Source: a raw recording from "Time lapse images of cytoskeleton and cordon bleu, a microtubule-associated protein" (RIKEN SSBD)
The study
The authors ask how microtubules affect condensate formation and actin assembly by the actin nucleator Cobl (cordon-bleu) at epithelial junctions, using cell recordings and assays with purified proteins.

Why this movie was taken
It is a cell-free control-type measurement, made to count photobleaching steps per spot. Purified FLAG-EGFP-tagged Cobl fragment D5 (residues 1001-1337, the tandem WH2 domains) at 5 nM lies on cleaned glass in 150 mM NaCl without crowding agent and is imaged by TIRF. No cells, actin or microtubules are present. Grey is EGFP fluorescence; single panel. There are 200 frames, each a running mean of 3 frames made by the authors, so abrupt changes are spread over neighbouring frames. Timing is uncertain: the file header gives 0.102 s per frame (about 20 s in all), the archive 0.5 s (about 100 s). The 25 x 25 pixel crop was enlarged 12x without interpolation, so each block is one original pixel. Scale is uncertain: 0.16 µm per original pixel (field 4 µm) in the file, half that in the archive. One fixed linear contrast is used; brightness cannot be compared with other movies.

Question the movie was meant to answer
How does the fluorescence of individual spots change over time, and how many discrete bleaching steps, if any, can be counted per spot?

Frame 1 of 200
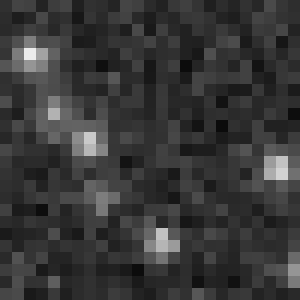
The purified Cobl fragment D5 is sitting on glass as sparse, separate particles, each reported by its EGFP tag. D5 carries Cobl's tandem WH2 domains, which in other work bind actin monomers and are needed together to nucleate a filament [PMC4559358]. Here there is no actin to bind, and at 5 nM without crowding agent, large condensates would not be expected, so the open question is how many D5 molecules make up each particle.

Bleaching is the counter: an EGFP chromophore goes dark all at once, so a particle with one active EGFP should drop to background in a single step, and one with two should usually drop twice. Immature or already bleached tags make the count a minimum, and blinking can mimic a step.

At the start, about six particles fluoresce within the field and a seventh is cut by its edge. Each covers only two to three pixels, as expected for objects below the resolution limit. Five lie in a loose diagonal row, probably by chance. The first in the row and the isolated particle are about equally bright, and the fourth emits about half as much, though clearly above background. That twofold spread could reflect different EGFP numbers, but also uneven illumination, height above the glass or the variable brightness of single protein fluorophores described in other work [PMC10875188]. Brightness alone cannot yet separate monomers from small oligomers.

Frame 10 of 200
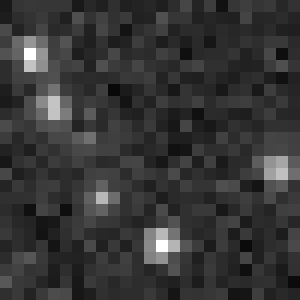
Two D5 particles lose most of their EGFP signal within nine frames (about 0.9 or 4.5 s, depending on the frame interval). The particle cut by the field edge is lost between frames 3 and 5. The third in the row falls from bright at frames 7-8 to a faint remainder at frame 10. After the three-frame averaging, both falls fit a single abrupt loss, probably bleaching of one active EGFP, though a long dark state or detachment from the glass would look the same until the particle stays dark.

The third particle also dimmed around frames 4-6 and recovered by frame 7, and bleaching cannot reverse. The isolated particle brightened by at least half by frame 3, where its peak exceeds the display range, then declined and was back near its starting level only at frame 10. That could be a second EGFP blinking on and off, a D5 molecule landing briefly, or movement relative to the evanescent field. Reversible changes this large mean that only drops that persist should count as steps. The other four particles remain lit.

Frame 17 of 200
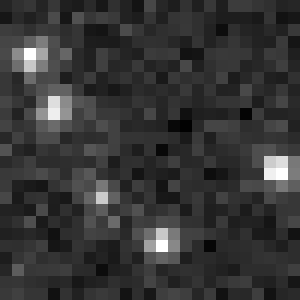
The five D5 particles still lit at frame 10 keep their EGFP signal through frame 17, and none shows a lasting step down. The third particle in the row stays near background, as does the site at the field edge, so bleaching or detachment becomes more likely than a brief blink for both losses, though a longer dark state is still possible.

The surviving particles fluctuate. The second in the row is nearly steady over frames 10-14, then brightens by about a quarter to a third at 15-17, above its starting level. The isolated particle brightens over 11-13, dips sharply at 14 and rises again by 17. At frame 14 the isolated particle falls while the second holds, so a lamp or focus change shared by the field cannot explain both. EGFP blinking, motion of a loosely held tag in the evanescent field, or photon noise could. With three-frame averaging, a one-frame excursion would spread over about three frames, so these plateaus may not be real states. The isolated particle's repeated rises hint at a second, blinking EGFP, but do not establish a dimer.

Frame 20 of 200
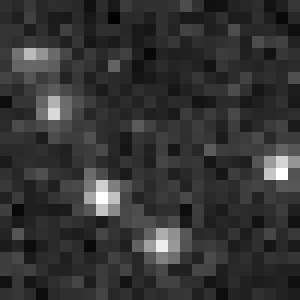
One D5 particle in the row gains EGFP signal and stays in place, a change bleaching cannot produce. It is the fourth, because the signal grows at exactly the site it has occupied since the start and the third site stays dark. Its emission roughly doubles, from frame 17 through 18-19 to a level at least matching its neighbours by 20. With the averaging, that ramp fits one abrupt gain. An EGFP may have returned from a dark state, another D5 molecule may have landed on or beside the first, or the tag may have moved closer to the glass. The doubling would suit a second emitter equal to the first, but one EGFP changing height or orientation could also do it. Either way, starting brightness underestimates how many EGFPs a site can show.

The first particle loses signal mainly between frames 19 and 20. That could be the start of a bleaching step, but it counts only if it persists. The second dims through 19 and partly recovers at 20, another reversible fluctuation. The last in the row and the isolated particle stay lit.

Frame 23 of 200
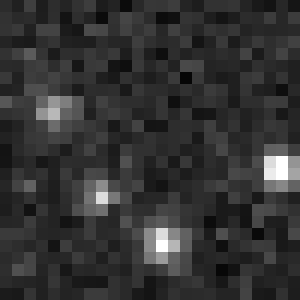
The first D5 particle in the row has now lost essentially all its EGFP signal, so the dimming noted at frame 20 was the start of a full loss. It falls in successive decrements from frame 19 and is close to background by 22-23, as expected when the three-frame average smears one abrupt drop. The simplest reading is one active EGFP bleaching, although this was one of the two brightest particles at frame 1. Initial brightness is therefore a poor guide to EGFP number here. Detachment, a long dark state, or two bleaching events too close together to resolve remain possible.

The fourth particle holds its gained signal through frame 22, then dims clearly at 23 without vanishing. This may be the end of a temporary bright state, through blinking or a second D5 leaving, but one frame cannot decide. The second also dims slightly at 23, while the isolated particle is at its bright level and the last in the row stays bright, so a field-wide drop in excitation is unlikely.

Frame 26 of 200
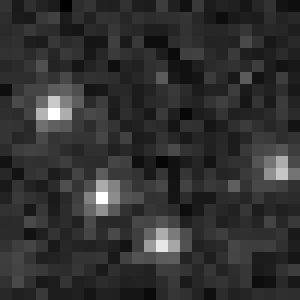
The isolated D5 particle loses a large part of its EGFP signal but stays lit. It falls from its brightest state at frame 23 through similar decrements to roughly half by 26. That ramp fits one abrupt drop smeared by the averaging, with at least one EGFP still emitting. It could be the first bleaching step of a particle carrying two active EGFPs, perhaps a dimer or two D5 molecules side by side. However, this particle has brightened and dimmed before, so blinking or tag movement relative to the glass is equally possible until the lower level holds.

The fourth particle dims further through 24-25, then regains its signal at 26, so its dimming at 23 was reversible and did not mark the end of its bright state. The second also recovers, steadily from 23 to 26. Neither dip counts as bleaching. The last in the row stays lit, a little dimmer at 26. The first and third sites and the field-edge site remain dark, strengthening the case for lasting losses there.

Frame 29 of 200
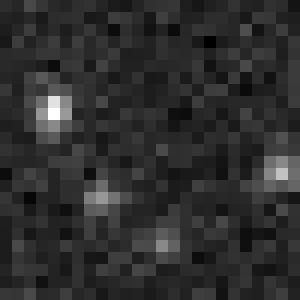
Two neighbouring D5 particles lose EGFP signal, but neither has reached background. The last in the row has been falling since frame 25: it dims at 26, changes little at 27, then fades through 28-29 to a little under half its signal at 26. A single abrupt loss is smeared over only about three averaged frames, so this longer, uneven fall does not fit one drop alone. The particle may first have flickered dimmer, as it did earlier, and then begun its loss, or it may have shown a brief intermediate level. The fourth stays near its bright level through 28, then drops to about two-thirds in one frame. It may be caught partway through a loss, and because it recovered from an earlier dip, this could be another blink. The second stays bright and the isolated particle is nearly steady, which argues against a field-wide drop in excitation; the two losses probably coincide by chance.

The isolated particle has roughly held its reduced level, with a small rise at 27. That modestly favours loss of one of at least two active EGFPs, perhaps on a dimer, but given its earlier reversals, the hold is too short to exclude blinking or movement.

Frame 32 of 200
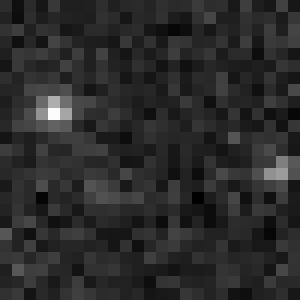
The last D5 particle in the row finishes losing its EGFP signal, reaching background by about frame 31 and staying there at 32. Counted from frame 25, its fall took about six frames, roughly twice what averaging would give one abrupt loss. A dim flicker followed by bleaching of one active EGFP is the simplest reading, since this particle dimmed and recovered earlier, but two closely spaced losses cannot be excluded, and neither can a longer dark state or detachment.

The fourth particle also falls, from half to two-thirds of its bright level at 29-30 to a faint signal at 31-32. That remainder is about half its dim start, yet still above noise at the same site, so the particle has not gone fully dark. Its bright spell from about frame 20 to 28 may have been one extra emitter switching on or arriving, then bleaching, blinking off or leaving; a single tag now poorly excited or blinking fast would leave a remainder too. I would not count a step yet.

The second particle stays bright. The isolated one dips at 30 and stays low through 32, still lit and without a clear second step.

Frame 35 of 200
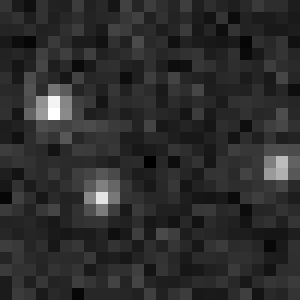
The fourth D5 particle in the row switches its EGFP signal back on, so its loss over frames 29-31 was reversible at that site. It stays faint through 33, rises slightly at 34 and is bright by 35, a ramp that fits one abrupt gain smeared by the averaging and perhaps not yet complete. The return is at the same place, within a small fraction of the particle's width, after only a few faint frames (roughly 0.3 or 1.5 s). This favours the same EGFP leaving a dim or dark state, or the tag swinging back toward the glass, over a new D5 landing there, though landing is not excluded. I had left bleaching open for the end of its bright spell; that now looks unlikely, and the fall should not be counted as a step.

The last particle stays dark through 35, which modestly strengthens a lasting loss. The second remains bright, and the isolated one fluctuates without a second step.

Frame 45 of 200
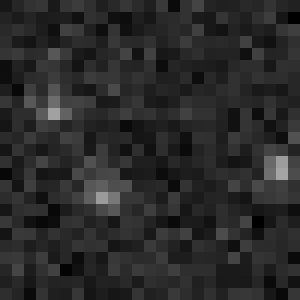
The fourth D5 particle falls to an intermediate EGFP level and stays there, rather than nearly vanishing as it did around frames 31-33. It is bright through frame 37, drops to a little over half within a frame, and then fluctuates around that level from 38 to 45. This is about the level it showed from the start to frame 17. Seven frames (about 0.7 or 3.5 s) is longer than the three-frame average can smear one step. A real intermediate state is therefore more likely than a loss caught midway. Two active EGFPs, one now off, would fit, but so would one EGFP blinking too fast to resolve or a tag held farther from the glass. Given the site's earlier reversals, this is not yet a bleaching step.

The second particle weakens modestly through 43, then loses about two-fifths of its remaining signal by 45. That may be an averaged step in progress or another reversible dip. The isolated particle brightens briefly at 39-40 and returns to its reduced level, so the losses are not field-wide. The sites already lost remain dark.

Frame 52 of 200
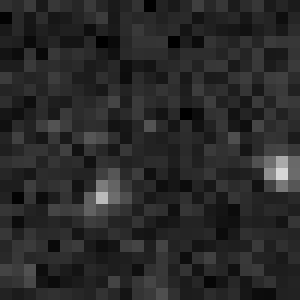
The second D5 particle in the row loses the rest of its EGFP signal, so its dimming by frame 45 was a loss in progress rather than another passing dip. It is faint at 46, at background by 47 and still dark at 52. The final fall fits one abrupt loss smeared by the averaging, most simply one active EGFP bleaching. However, this particle has dipped and recovered several times, and about five dark frames (0.5 or 2.5 s) cannot exclude a long dark state or detachment.

The isolated particle brightens, climbing from 47 to 50 and holding through 52. This rise stays within the range it has covered since frame 26 and well short of its usual level before frame 23. Its drop at frames 23-26 has therefore not reversed and has now lasted about 26 frames (2.7 or 13 s), which strengthens the case for a first lasting loss there, probably one of two active EGFPs. A lasting change in the tag's height or orientation remains possible.

The fourth dips at 48-49 and recovers, with no new step.

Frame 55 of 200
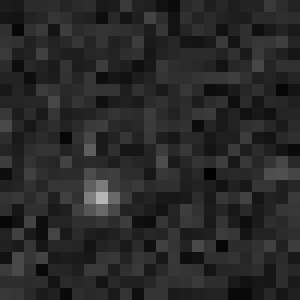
The isolated D5 particle loses nearly all its EGFP signal, while the fourth, the only other one still lit, shows no lasting change. The isolated particle dims slightly at frame 53, more at 54, and drops most steeply into 55, leaving a faint residue. The averaging could spread one abrupt loss this way, with flicker making the decrements unequal, and the residue may be the tail of the averaging.

This loss starts from the reduced level the particle has held since about frame 26, not from its original brightness. The site has therefore stepped down twice, first by about two-fifths at 23-26 and now almost to background, with a plateau of about 27 frames (2.8 or 13.5 s) between. Two active EGFPs bleaching in turn, in a dimer or on two D5 molecules side by side, is a good reading. One EGFP that first settled into a dimmer position or state could also do it, and blinking or detachment is not excluded until the darkness lasts, so the second step is provisional.

The fourth particle dips at 53 and recovers by 55, which rules out a sustained field-wide loss of excitation.

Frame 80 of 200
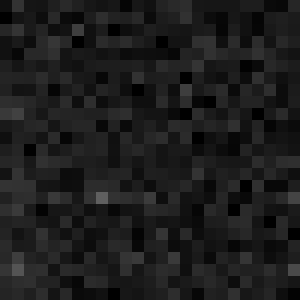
The fourth D5 particle in the row, the last one clearly lit, loses nearly all its EGFP signal between frames 77 and 80, just after one of its brightest moments. Before that, its signal rises by 57-59, falls back by 63-64, wavers through 72 and recovers strongly by 76, all at the same site. Its earlier half-level was therefore not permanent loss of one EGFP. Blinking or tag movement in the evanescent field explains these reversals better.

The final fall fits one abrupt loss completed within four frames (0.4 or 2 s), and no plateau is seen, though a brief one could be missed. One EGFP of fluctuating brightness is probably sufficient, but this site has gone nearly dark and recovered before, so bleaching remains provisional. The residue at 80 may be the tail of the averaging.

The isolated site, lost by 55-56, shows no strong recovery, which supports a lasting loss there. The background falls across the whole field by about a fifth in one abrupt drop at 64-67. Diffuse EGFP bleaching would be gradual, and the fourth particle brightens during the same frames, so a change in stray light or detector level is more likely than weaker excitation.

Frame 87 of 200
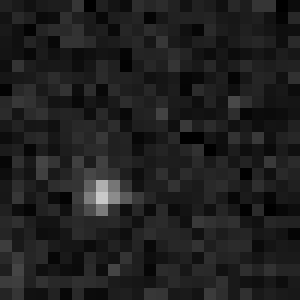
The fourth D5 particle in the row switches its EGFP signal back on, so its loss by frame 80 should not be counted as a provisional bleaching step. The site stays near background through 81-84, is still faint at 85, then brightens at 86 and much more at 87. With the averaging, that ramp fits one abrupt gain. It rises straight to about its bright level, without stopping at its usual intermediate one; two EGFPs would have to return almost together, so one EGFP with variable brightness is the simpler reading.

The signal returns at the same place, after roughly five faint frames (0.5 or 2.5 s). This is the second near-complete loss reversed at this site. One EGFP leaving a dark state, or a loosely held tag moving back toward the glass, would explain the repeats with the fewest molecules; a fresh D5 landing at the same place is possible but less likely.

The isolated site gives a brief, weak flash at 83-86, in its old position and at most about half its earlier level. An EGFP may still be blinking there, or a D5 may have touched down, so its loss by 55-56 may not have been complete bleaching. The second has now been dark for about 40 frames, so lasting loss there is better supported, though bleaching and detachment remain indistinguishable.

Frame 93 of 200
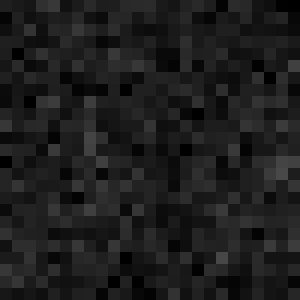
The fourth D5 particle in the row, the only one still strongly emitting, stays bright through frame 89 and then loses its EGFP signal again. It drops at 90, changes little at 91, is faint at 92 and near background at 93. One abrupt loss smeared by the averaging would take about three frames, so this four-frame fall needs only some added flicker or noise. The one-frame pause at 91 is too short to count as a second emitter's plateau.

This is the third near-complete loss here, ending a lit spell of about six frames (0.6 or 3 s). Because the two earlier losses reversed after about three and five faint frames, a single dark frame cannot separate bleaching or detachment from another EGFP dark state or tag movement. I would not count a step yet.

As the fourth fades, the isolated site shows a second weak signal at 92-93, in its old position and separate from the fourth. Its EGFP may be flickering after its main loss, or a D5 may be touching down there. A faint, broader patch near the field edge, present on and off since about frame 80, is gone by 93; it may have been a D5 molecule held loosely or out of focus, or diffuse background.

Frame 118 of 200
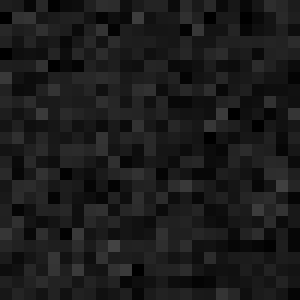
The fourth D5 particle switches its EGFP signal back on and then fades to background. The signal returns at the fourth site itself, so its loss at frame 93 was reversible too, not bleaching. It is already returning at 95, bright by 97 and strongest at about 102, so failing excitation did not cause the darkness at 93.

The signal falls at 103-105 to about two-thirds of its level at 98-104, holds there through 109, is halfway down that last step at 110 and is gone by about 112. Three-frame averaging cannot stretch one abrupt loss over this interval. A second active EGFP would fit the short plateau, but so would one EGFP blinking faster than the averaging resolves, or a loosely held tag moving away from the glass. Earlier reversals favour these, so I would not count two steps.

The site is dark from about 112 to 118, a gap only slightly longer than earlier reversible ones, so bleaching and detachment remain unproven. The isolated site stays faintly lit until about 96-97, while the fourth is already returning, which confirms that the two are separate. It then returns to background apart from a trace near 110.

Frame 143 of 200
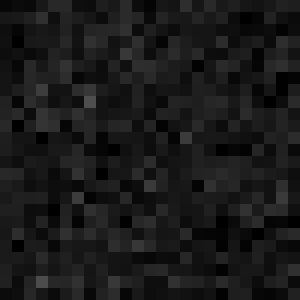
No D5 particle shows a convincing return of EGFP signal between frames 118 and 143. Most of the brighter pixels stand alone, shift from frame to frame and lack the two-to-three-pixel footprint of the earlier particles, so they are best read as noise. A faint patch at the second site around 131-133 lies at the very edge of the noise, too weak and brief to call a blink.

The fourth site has now shown no clear signal since about frame 112, about 30 frames (3 or 15 s). Its earlier dark spells reversed within roughly three to five frames, so a lasting loss is now the better reading: probably its EGFP finally bleached after repeated blinking or tag movement. Detachment or an unusually long dark state remains possible, and a very brief flash could have been missed.

No new D5 landing is evident either, which modestly weakens fresh binding as the cause of the earlier returns. With nothing lit, the particles themselves can no longer show that excitation is intact. This silence adds no step to the count.

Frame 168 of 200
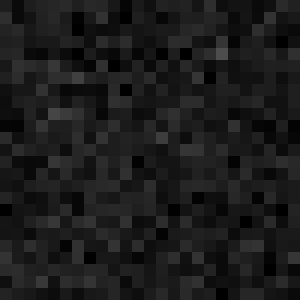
The D5 sites stay dark from frame 143 to 168, with no convincing return of EGFP signal. A few faint pixel pairs appear, including two at 168, but they barely exceed the noise in any one frame, so I would not call them blinking or a fresh D5 landing.

The fourth site, the last one clearly lit, has now gone about 55 frames (5.6 or 28 s) without clear signal, far beyond its earlier dark spells of a few frames. That further favours permanent bleaching of its EGFP, or detachment, over another reversible dark state. Darkness cannot separate those two, because a D5 molecule with a bleached tag may still sit on the glass unseen. A flash of only a frame or two could also have been missed. The interval supports the earlier losses as lasting but adds no step to the count.

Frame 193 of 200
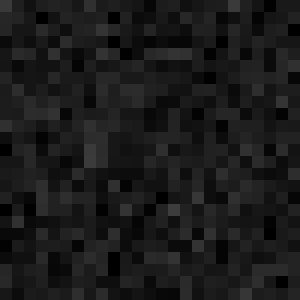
The D5 particles remain without a convincing EGFP signal from frame 168 to 193. A faint patch at 193 has roughly the footprint of a particle, but it barely exceeds the noise. It lies beside the old third site, so a weak blink or a brief D5 landing cannot be excluded, but a single frame is not enough to call either.

The fourth site has now gone about 80 frames (8 or 40 s) without clear signal, so its EGFP has most likely bleached, or the molecule has left the glass. Across the movie, most sites reached background without a lasting intermediate level. One active EGFP is the simplest reading for those, as expected for mainly monomeric D5. It is not proof, because untagged, immature or already bleached partners would be invisible. The isolated site is the exception, with a long reduced plateau before its main loss that suits two EGFPs, though its later weak flashes blur the count. The fourth site switched levels too often to be counted.

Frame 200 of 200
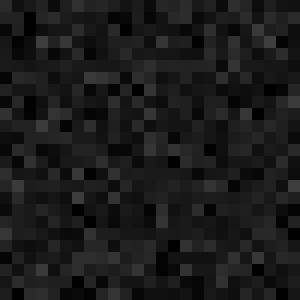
The D5 particles end the movie without recovering visible EGFP signal in any single frame. The faint patch at frame 193 leaves only a trace at 194 and is gone by 195, and a similar patch near the field edge at 194-195 also disappears. Because neighbouring averaged frames share raw data, noise can persist this long, so neither patch establishes a blink or a new D5 landing.

Yet taken together, the frames after about 120 retain a very weak signal at the second and third sites, some 5-10% of their former brightness, and none at the first, fourth, last or isolated sites. Some D5 may therefore still be there with an EGFP that is rarely on or poorly excited, and those two losses may not be complete bleaching or detachment.

The fourth site has now stayed dark for about 87 frames (9 or 44 s), far longer than its earlier reversible gaps. Its EGFP has probably bleached, although detachment of D5 would look the same.

This last interval adds no step, and the count remains provisional: most sites are compatible with one final loss, and only the isolated particle shows two well-separated drops, the second followed by weak flashes. That fits mostly single D5 molecules under these conditions, but a handful of particles, some of them strongly fluctuating, cannot exclude dimers or partners with inactive tags.

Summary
The purified EGFP-tagged D5 fragment, Cobl's tandem WH2 region, lies on glass as separate particles that lose fluorescence one by one. With no actin present, the signal reports active EGFP near the surface, not nucleation. About six particles and one at the field edge are lit at frame 1. The edge particle is lost by frame 5 (about 0.5 or 2.5 s, depending on the frame interval), the third in the row by 10-11, the first by 22-24, the last by 31 and the second by 47 (about 5 or 24 s). The isolated particle drops by about two-fifths at 23-26, holds that level for about 27 frames and is lost by 56, apart from weak flashes at 83-86 and 92-97. The fourth particle repeatedly dims or darkens and recovers at one fixed site until about frame 112 (11 or 56 s). No convincing signal returns in single frames after that.

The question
The movie answers this partly. Three sites (field edge, third and first in the row) each support one provisional step, because the loss takes only as long as the averaging allows: frames 3-5, 8-11 and 19-23. The second also ends in one loss (43-47), after reversible dips. The last in the row falls over about six frames (25-31), twice the averaging time, so a dim flicker before its loss, or two close losses, must be allowed. The isolated particle is the best candidate for two steps (23-26 and 53-56), but its brightness varies and its later flashes show that the second loss was not simply final. The fourth cannot be counted: its gains and partial levels at 17-20, 23-26, 29-45 and 76-112 are not simple bleaching. Mostly monomeric D5 is the simplest reading, with a possible dimer at the isolated site; inactive tags, detachment and the small sample leave it unproven.

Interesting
1. The fourth particle switches between two levels about twofold apart, doubling at 17-20, and twice returns from faint or dark to its bright level in one ramp (33-36 and 84-87). Two EGFPs would have to return together, so one tag changing state, height or orientation seems likelier, with moderate confidence. Unaveraged recordings and an immobilised EGFP monomer would help.

2. Its darkening and recovery between frames 77 and 97 occur in place, so blinking or a flexible tether seems likelier than rebinding. A full-length Cobl particle in the companion recording also goes nearly dark for a few frames and returns, so this is probably not peculiar to D5. Varying laser power tests photophysics, varying the D5 concentration tests rebinding, and a second dye on D5 tests whether the protein stays.

3. Averaged over frames 121-200, the second and third sites keep about 5-10% of their former signal, while the first, fourth, last and isolated sites keep none. Some D5 may remain there with a rarely emitting EGFP; confidence is moderate for the signal and low for the cause. Longer exposures at these sites would test it.

4. The background falls gradually early on, which may be diffuse EGFP bleaching or drift, and then by about a fifth in one abrupt, field-wide drop at 64-67 while the fourth particle brightens. That drop is more likely stray light or detector level than loss of D5 or excitation. A dark-frame or laser-power record would settle it.

